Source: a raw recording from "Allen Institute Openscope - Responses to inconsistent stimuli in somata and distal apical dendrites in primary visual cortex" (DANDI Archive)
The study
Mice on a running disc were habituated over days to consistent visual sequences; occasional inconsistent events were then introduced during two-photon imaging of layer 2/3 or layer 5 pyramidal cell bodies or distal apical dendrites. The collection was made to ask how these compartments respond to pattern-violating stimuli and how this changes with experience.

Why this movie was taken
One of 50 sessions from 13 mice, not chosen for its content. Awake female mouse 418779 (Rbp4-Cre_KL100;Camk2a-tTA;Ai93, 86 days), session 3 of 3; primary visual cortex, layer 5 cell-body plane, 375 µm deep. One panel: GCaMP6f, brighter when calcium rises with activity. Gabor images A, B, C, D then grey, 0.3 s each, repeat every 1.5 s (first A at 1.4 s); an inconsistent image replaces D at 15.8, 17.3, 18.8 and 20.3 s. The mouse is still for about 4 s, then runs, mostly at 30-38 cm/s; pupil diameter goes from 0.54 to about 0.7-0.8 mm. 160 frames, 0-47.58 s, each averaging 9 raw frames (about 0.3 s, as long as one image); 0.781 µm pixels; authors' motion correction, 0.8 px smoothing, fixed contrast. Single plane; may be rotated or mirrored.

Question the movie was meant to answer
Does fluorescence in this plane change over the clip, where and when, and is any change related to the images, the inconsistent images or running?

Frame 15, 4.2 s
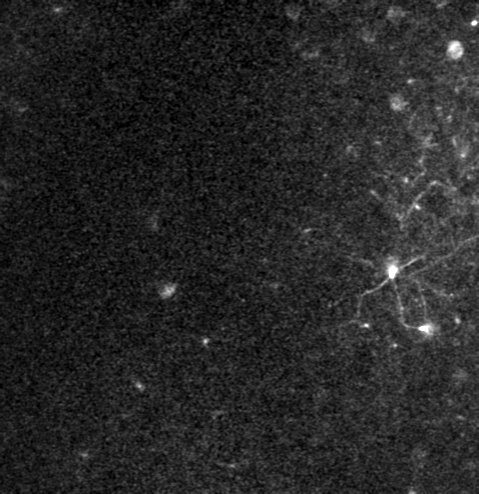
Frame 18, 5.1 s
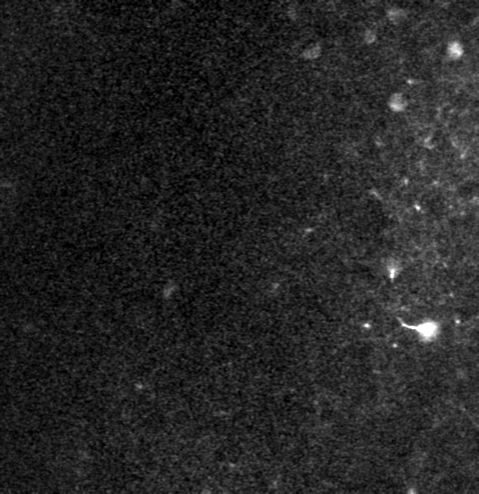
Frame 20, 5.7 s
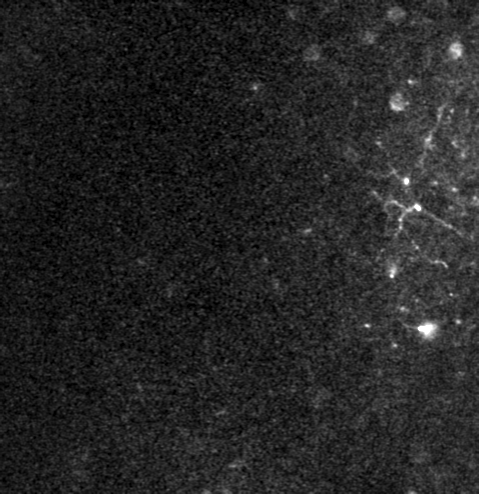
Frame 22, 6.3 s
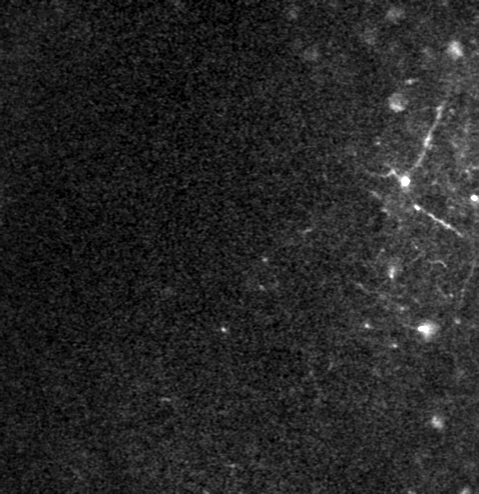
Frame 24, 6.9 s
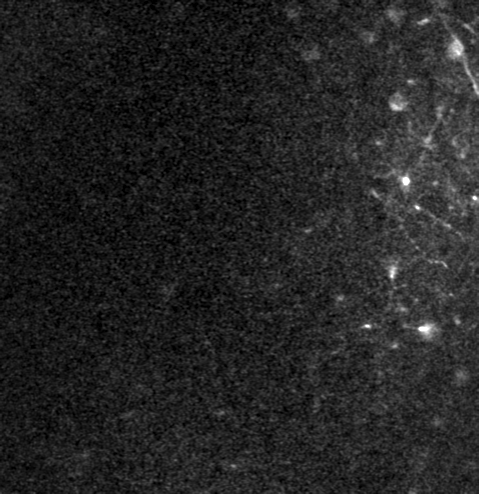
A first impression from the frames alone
Two small profiles share the C time slot but mostly take opposite cycles. Seen: the near profile flares only during C, in 17 of 31 cycles. The farther profile flares in 8 cycles (for example 18.6, 23.0, 29.0, 35.0, 38.0, 45.5 s), seven of them when the near one is silent or only weakly visible; both respond clearly only at 42.5 s. Known: most mouse V1 neurons are orientation selective, and the patches' mean orientation varies between repeats. Inference: the two prefer different orientations of the same image. Mutual inhibition through local interneurons, or chance with few events, remain possible. This near-complementary, single-image reliability would be lost if cycles were averaged.

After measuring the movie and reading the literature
Two neuron parts answer different repeats of an image
Two tiny bright spots in one mouse's visual cortex flash at the same point of a repeating picture sequence but on different repeats (together in only 1 of 31), and other spots' earlier activity in the same repeat predicts which one flashes, as expected if each prefers a different tilt of the pictures, although the tilt itself could not be checked.

What could not be tested comes first: the clip carries no orientation labels, so neither spot's tuning was measured, and this is one pair in one movie.

In this layer 5 plane two spots about 5 µm wide and 120 µm apart light up around the third image, C. Their size, and curved processes joined to one, suggest cut dendrites (inference). The first reader's counts hold: near in 17 of 31 cycles, far in 8, both in 1, where 4.4 are expected. Across cycles r=-0.57, permutation p=0.0003. Image shifts do not differ, although two bright cell bodies correlate weakly with the pair. Frames average 0.3 s and slip 0.11 s against the stimulus, which blurs timing but cannot make spots take opposite cycles; removing the trend leaves r=-0.61. Running and the previous cycle do not explain it.

The design offers an indirect test. Images within one repeat share a mean orientation drawn from four. If that decides which spot fires, structures answering image B should already reveal it. I took the six B-locked spots found by slot locking alone. Four fire with the near spot (6 of 7, 10 of 11, 8 of 9 and 10 of 11 events in near cycles, none in far cycles), one with the far spot (5 of 6, none near), and one shows no relation. No permutation of 5000 matches this jointly. Once these six are accounted for, the opposition shrinks to -0.16, which shuffled markers do not do. It holds late in the clip, where B frames barely touch C. Against it, choosing predictors in half the cycles generalised in one direction but not the other, and the A slot predicted nothing.

So a stimulus-linked or slow variable shared within a repeat is shown; that it is orientation is inferred, about 85% likely. Slow gaze shifts are untested. Competition between the two is not needed, and a weak one is not excluded.

The second Gabor movie has slot-locked spots but no opposed pair (0 of 15); the same mouse's two flowing-squares movies have no slot-locked spots.

The authors already decode mean Gabor orientation from this dataset, including layer 5 somata in session 3, and differing orientation preferences among layer 5 apical dendrites are published. What remains is one clear example of known tuning, and a reminder that averaging over cycles hides it.

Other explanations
Another per-repeat variable, such as slow eye position or state, about 7%: could also be shared across slots; gaze was not available here. State acting as a simple gain is disfavoured because near and far go opposite ways and running does not correlate.
Mutual inhibition as main cause, about 4%: predictable from the earlier slot, both strong at 42.5 s, and no significant residual (-0.16; -0.22, p=0.22). A small contribution is untested: within-group rho -0.17, -0.32, -0.37, all negative, none significant, 7-13 cycles each.
Chance, about 2%: the pair was picked by eye, which its p=0.0003 does not correct for; the blind B-slot test does not share that choice of spots.
Previous-cycle adaptation or alternation, about 1%: 44% of cycles after a near event against 64% after none, p=0.30.
Focus, motion, frame averaging or clip excerpting, about 1%: see observation; small depth movement is not fully excluded, since two bright cell bodies correlate weakly.

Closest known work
Nearest: PMC10860604 (opened, passages): same dataset, mean Gabor orientation decoded from populations, including layer 5 somata in session 3. Left over here: only a one-pair, cycle-by-cycle illustration; no new principle.
PMC5078743 (opened, passages): layer 5 apical dendrites imaged in cross-section in mouse V1, differing orientation preference within a bundle. Differs: gratings, OGB-1, anaesthesia, shallower plane.
PMC6974354 (opened, passages): high trunk-soma coupling in awake V1 layer 5. Differs: no comparison of cells on one image.
PMC4974656 (opened, passages; opening): diverse, weakly clustered tuning in mouse V1. Differs: flashed gratings, cell bodies.
PMC10192216 (opened): descriptor.

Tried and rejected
- Orientation labels: not in the clip, so tuning could not be tested directly.
- Motion: no difference in shift; two bright cell bodies correlate weakly with the pair.
- History, running: no effect. Trend in time: none.
- Negative relation inside marker groups: not significant.
- A-slot prediction: none. D and grey slots predict in the whole-set test, but C decay tails could contribute, so not used; single-spot maximum tests there p=0.09 and 0.11.
- Split-half selection of B-slot predictors: one direction significant, one not.
- My first B-slot marker group was partly picked after seeing its correlation; replaced by the six blind spots.
- My first draft gave the C frame as always about 0.1 s late; it slips by 0.11 s over the clip.
- Opposed pair in the other Gabor movie: none, though the same search recovers the pair here.

